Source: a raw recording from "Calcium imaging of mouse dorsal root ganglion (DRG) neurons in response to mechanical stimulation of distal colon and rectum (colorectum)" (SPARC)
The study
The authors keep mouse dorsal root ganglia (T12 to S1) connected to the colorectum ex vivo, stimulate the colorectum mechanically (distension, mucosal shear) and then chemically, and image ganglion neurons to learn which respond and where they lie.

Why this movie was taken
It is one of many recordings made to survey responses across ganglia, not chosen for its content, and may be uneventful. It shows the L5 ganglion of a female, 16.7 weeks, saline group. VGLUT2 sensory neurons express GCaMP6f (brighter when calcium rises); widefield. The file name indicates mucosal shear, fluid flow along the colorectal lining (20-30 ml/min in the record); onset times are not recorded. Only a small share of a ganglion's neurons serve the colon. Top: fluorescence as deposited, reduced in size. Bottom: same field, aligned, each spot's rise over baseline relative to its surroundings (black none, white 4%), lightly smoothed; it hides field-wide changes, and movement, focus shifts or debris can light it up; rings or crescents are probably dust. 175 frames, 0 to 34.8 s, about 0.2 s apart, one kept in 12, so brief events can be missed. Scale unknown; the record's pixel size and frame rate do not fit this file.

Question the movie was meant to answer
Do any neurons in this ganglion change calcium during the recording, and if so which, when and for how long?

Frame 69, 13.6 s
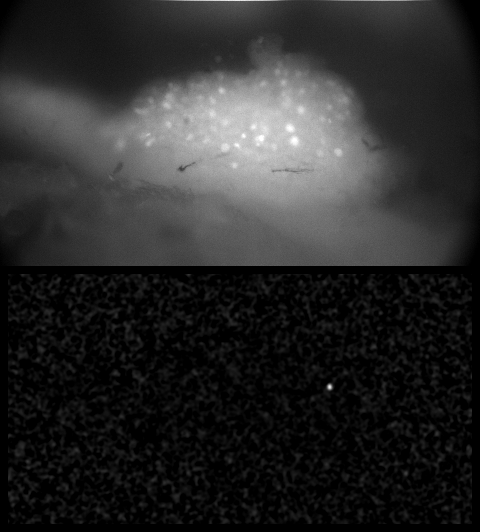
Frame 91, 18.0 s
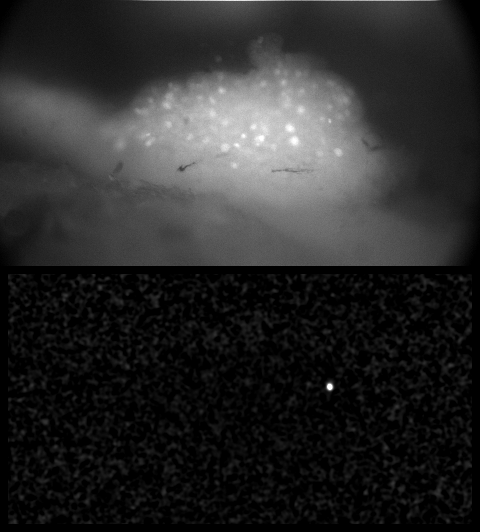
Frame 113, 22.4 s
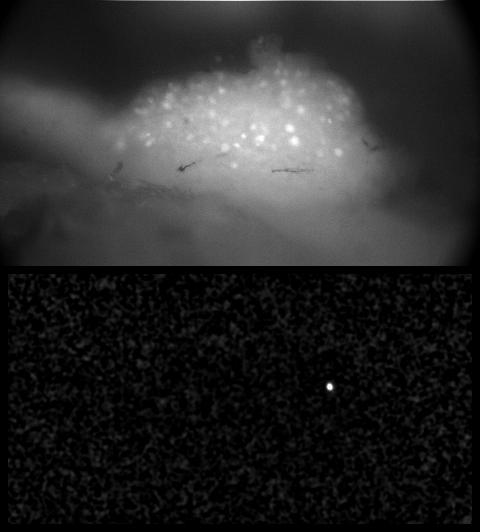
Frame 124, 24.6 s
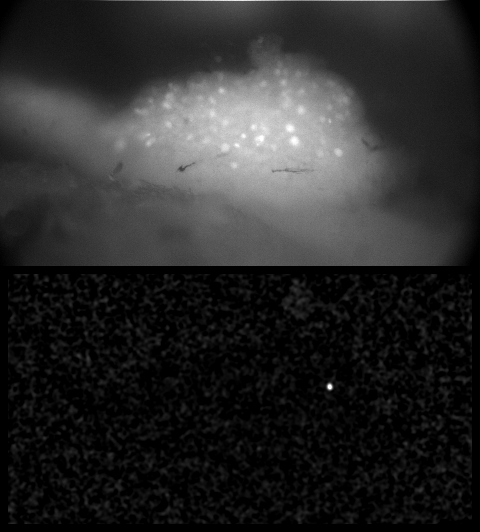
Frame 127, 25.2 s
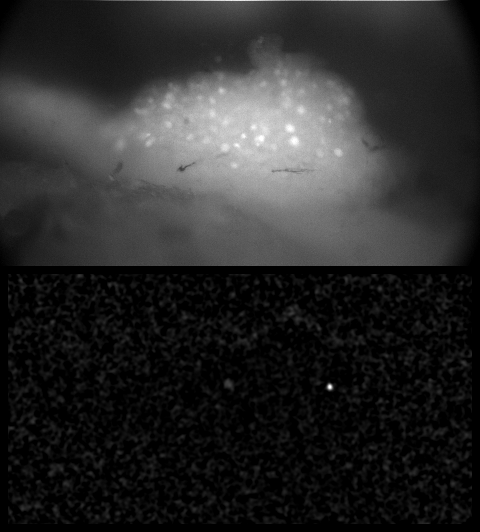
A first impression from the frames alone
The flank response looks like a dynamic-plus-static firing profile seen through a slow calcium filter. Seen in frames and earlier measurements: this soma rises from about 13 s, peaks near +14% at about 16 s, holds near +11% with a slight second rise at 21-22 s, declines from about 22.5 s and is at baseline by about 28.8 s. It recovers with a time constant near 3 s, as it did at the start of the movie. Inference: in a leaky integrator with that constant, reaching +14% within about 3 s needs early calcium entry roughly twice what is needed to hold +11%. The cell therefore probably fired fast at onset, adapted to about half that rate, then slowed over seconds rather than stopping at once: the signal fell by only about a quarter in 2.2 s, when pure clearance would remove about half. Such a profile is typical of slowly adapting mechanoreceptors, but a spontaneous up-state would also fit. It is the best candidate here for a stimulus-locked response, yet shear timing is missing.

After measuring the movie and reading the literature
Neuron's bout misses the flow's estimated timing
In one recording, one small sensory neuron brightens, sags and fades as if firing fast and then slower, but small tissue shifts suggest the gut flow began about 6 seconds before this bout and ended about 5 seconds after it, so a direct response to flow is not supported and ongoing bursting is more likely, though untested.

The tests that would settle this (valve log, repeated timed flow, nerve block, full-rate trace) cannot be run here. What follows concerns one bout in one neuron.

The bout is real. In the deposited fluorescence the cell rises from 13.0 s to 90% of its peak by 14.6 s, reaches 13%, sags to 10%, shows a small hump near 21-22 s, and is back to about 1% by 28.8 s. Eighteen of eighteen choices of spot size, background ring and alignment, including unaligned pixels, give the same shape. Subsampling one frame in twelve cannot make a ten-second profile, though it hides spikes.

The firing inference is partly right. Both recoveries have matching time constants, and steady entry through a slow filter cannot give this shape, while high then lower entry can, about twofold. Supralinear or saturating indicators do not remove the early peak. But entry falls, rises again at 19-21 s and falls before stopping near 24.2 s, so it is not simple adaptation.

The link to the stimulus is not supported. The gut tugs on the ganglion: in both L5 distension movies, field movement reproduces the published 5-s pressure steps. In both L5 shear movies small opposite steps mark an epoch, 7.4 to about 29 s here and 4.4 to 26.4 s in the other. The start here is clear, the end weaker. T13 and L1 also move during a long epoch, with looser edges. If these epochs are the flow, which is inferred, the neuron starts 5.6 s after flow begins and stops 4.7 s before it ends. It was also decaying in the first frames, before inferred flow.

Ongoing bursting is the likelier account (about 60%), but spontaneity is untested. One other cell, at (338,80), bursts in four of four L5 movies, in both stimuli, at differing times, although one of its bursts here starts just after the inferred flow onset. Of 12 detected onsets in the two L5 shear movies, 7 fall inside flow, as chance predicts, and 2 just after it begins. Lying inside the flow epoch says little: a bout of this length would do so 44% of the time. A delayed response remains possible. The same pixels show a weak event in the largest distension step, one event only.

The nearest paper opened reports unprompted calcium fluctuations in 79 of 1616 DRG neurons in vivo; another calls spontaneous activity rare in healthy individuals. The source paper's passages read describe neither adaptation of bouts nor ongoing bursts; its figures were not seen. What is left as new is one bout's profile and its mismatch with a movement-derived clock.

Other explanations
1. Shear-driven slowly adapting afferent with a dynamic onset, as proposed (about 10%): for, early/plateau ratio about 2; against, 5.6 s lag, re-acceleration at 19-21 s and early stop. 2. Delayed drive, such as a contraction or fluid reaching a distant field (about 20%): fits lag and containment; no record of either. 3. High-threshold distension afferent that also bursts (overlaps the favoured view): the same pixels rise 3% from about 25.6 s, 1.4 s after the largest distension step, during stable displacement; one event, chance of onset in that step 14%. 4. Constant firing through slow clearance: rejected. 5. Indicator non-linearity making the peak: not with Hill 1-3 or three saturating ceilings; calcium-dependent clearance untested. 6. Motion, focus, debris, averaging or display (under 3%): raw unaligned pixels give the same shape. The bottom panel is clipped at 4% and was not used for it. Keeping 1 frame in 12 cannot create a 10-s profile but hides spikes and fine onset timing; size reduction and out-of-focus haze dilute amplitude.

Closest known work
Nearest: PMC5898788 (opened in part): in vivo GCaMP6s, 79 of 1616 DRG neurons (about 5%) fluctuate without stimulation. Same: unprompted calcium activity in DRG somata. Differs: in vivo, another indicator, not colon; no bout profile in the passages read. PMC7991386 (opened in part): same preparation and stimuli; no adaptation or ongoing bursts in passages read. PMC6513768 (opened in part): the 7 L5 colorectal cells of 791 were all high-threshold muscular, none shear-responsive, which makes a shear cell in L5 less expected; the 2021 paper counts L5 within its lumbosacral group. PMC11017743 (opened in part): spontaneous DRG calcium activity blocked by lidocaine in inflamed mice; says such activity is rare in healthy individuals, and that GCaMP6 saturates at low rates. PMC12140901 (opened in part): clustered firing only after nerve injury, which speaks against that form here. Left as new: only this one bout's profile and its timing against a movement-derived clock.

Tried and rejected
Against my reading: the end-of-flow step is weak (0.084 against 0.054 elsewhere); movement in T13 and L1 spans 2.0-26.8 s and 3.6-27.4 s, so '22 s in 4 of 4' was too tidy and is withdrawn; the step detector found none in T13 and only the onset in L1. Pump pulsation was sought in the main movie and not found. The burst-onset detector found 12 onsets in 11 L5 cell traces, 7 inside the inferred flow, as chance predicts (63% of time), and 2 within 1 s after its start; it missed bursts visible by eye, so it is a weak test. No cell serves as a positive control for shear locking. The plateau ratio depends on tau (1.6-1.8 at 1.8 s to about 2.5 or more at 3.5 s, read). Rejected: constant firing, indicator non-linearity, motion, debris, choice of spot. Uninformative: the two lyr2 movies. Cannot be run: valve log, repeated timed flow, nerve block, full-rate deconvolution.

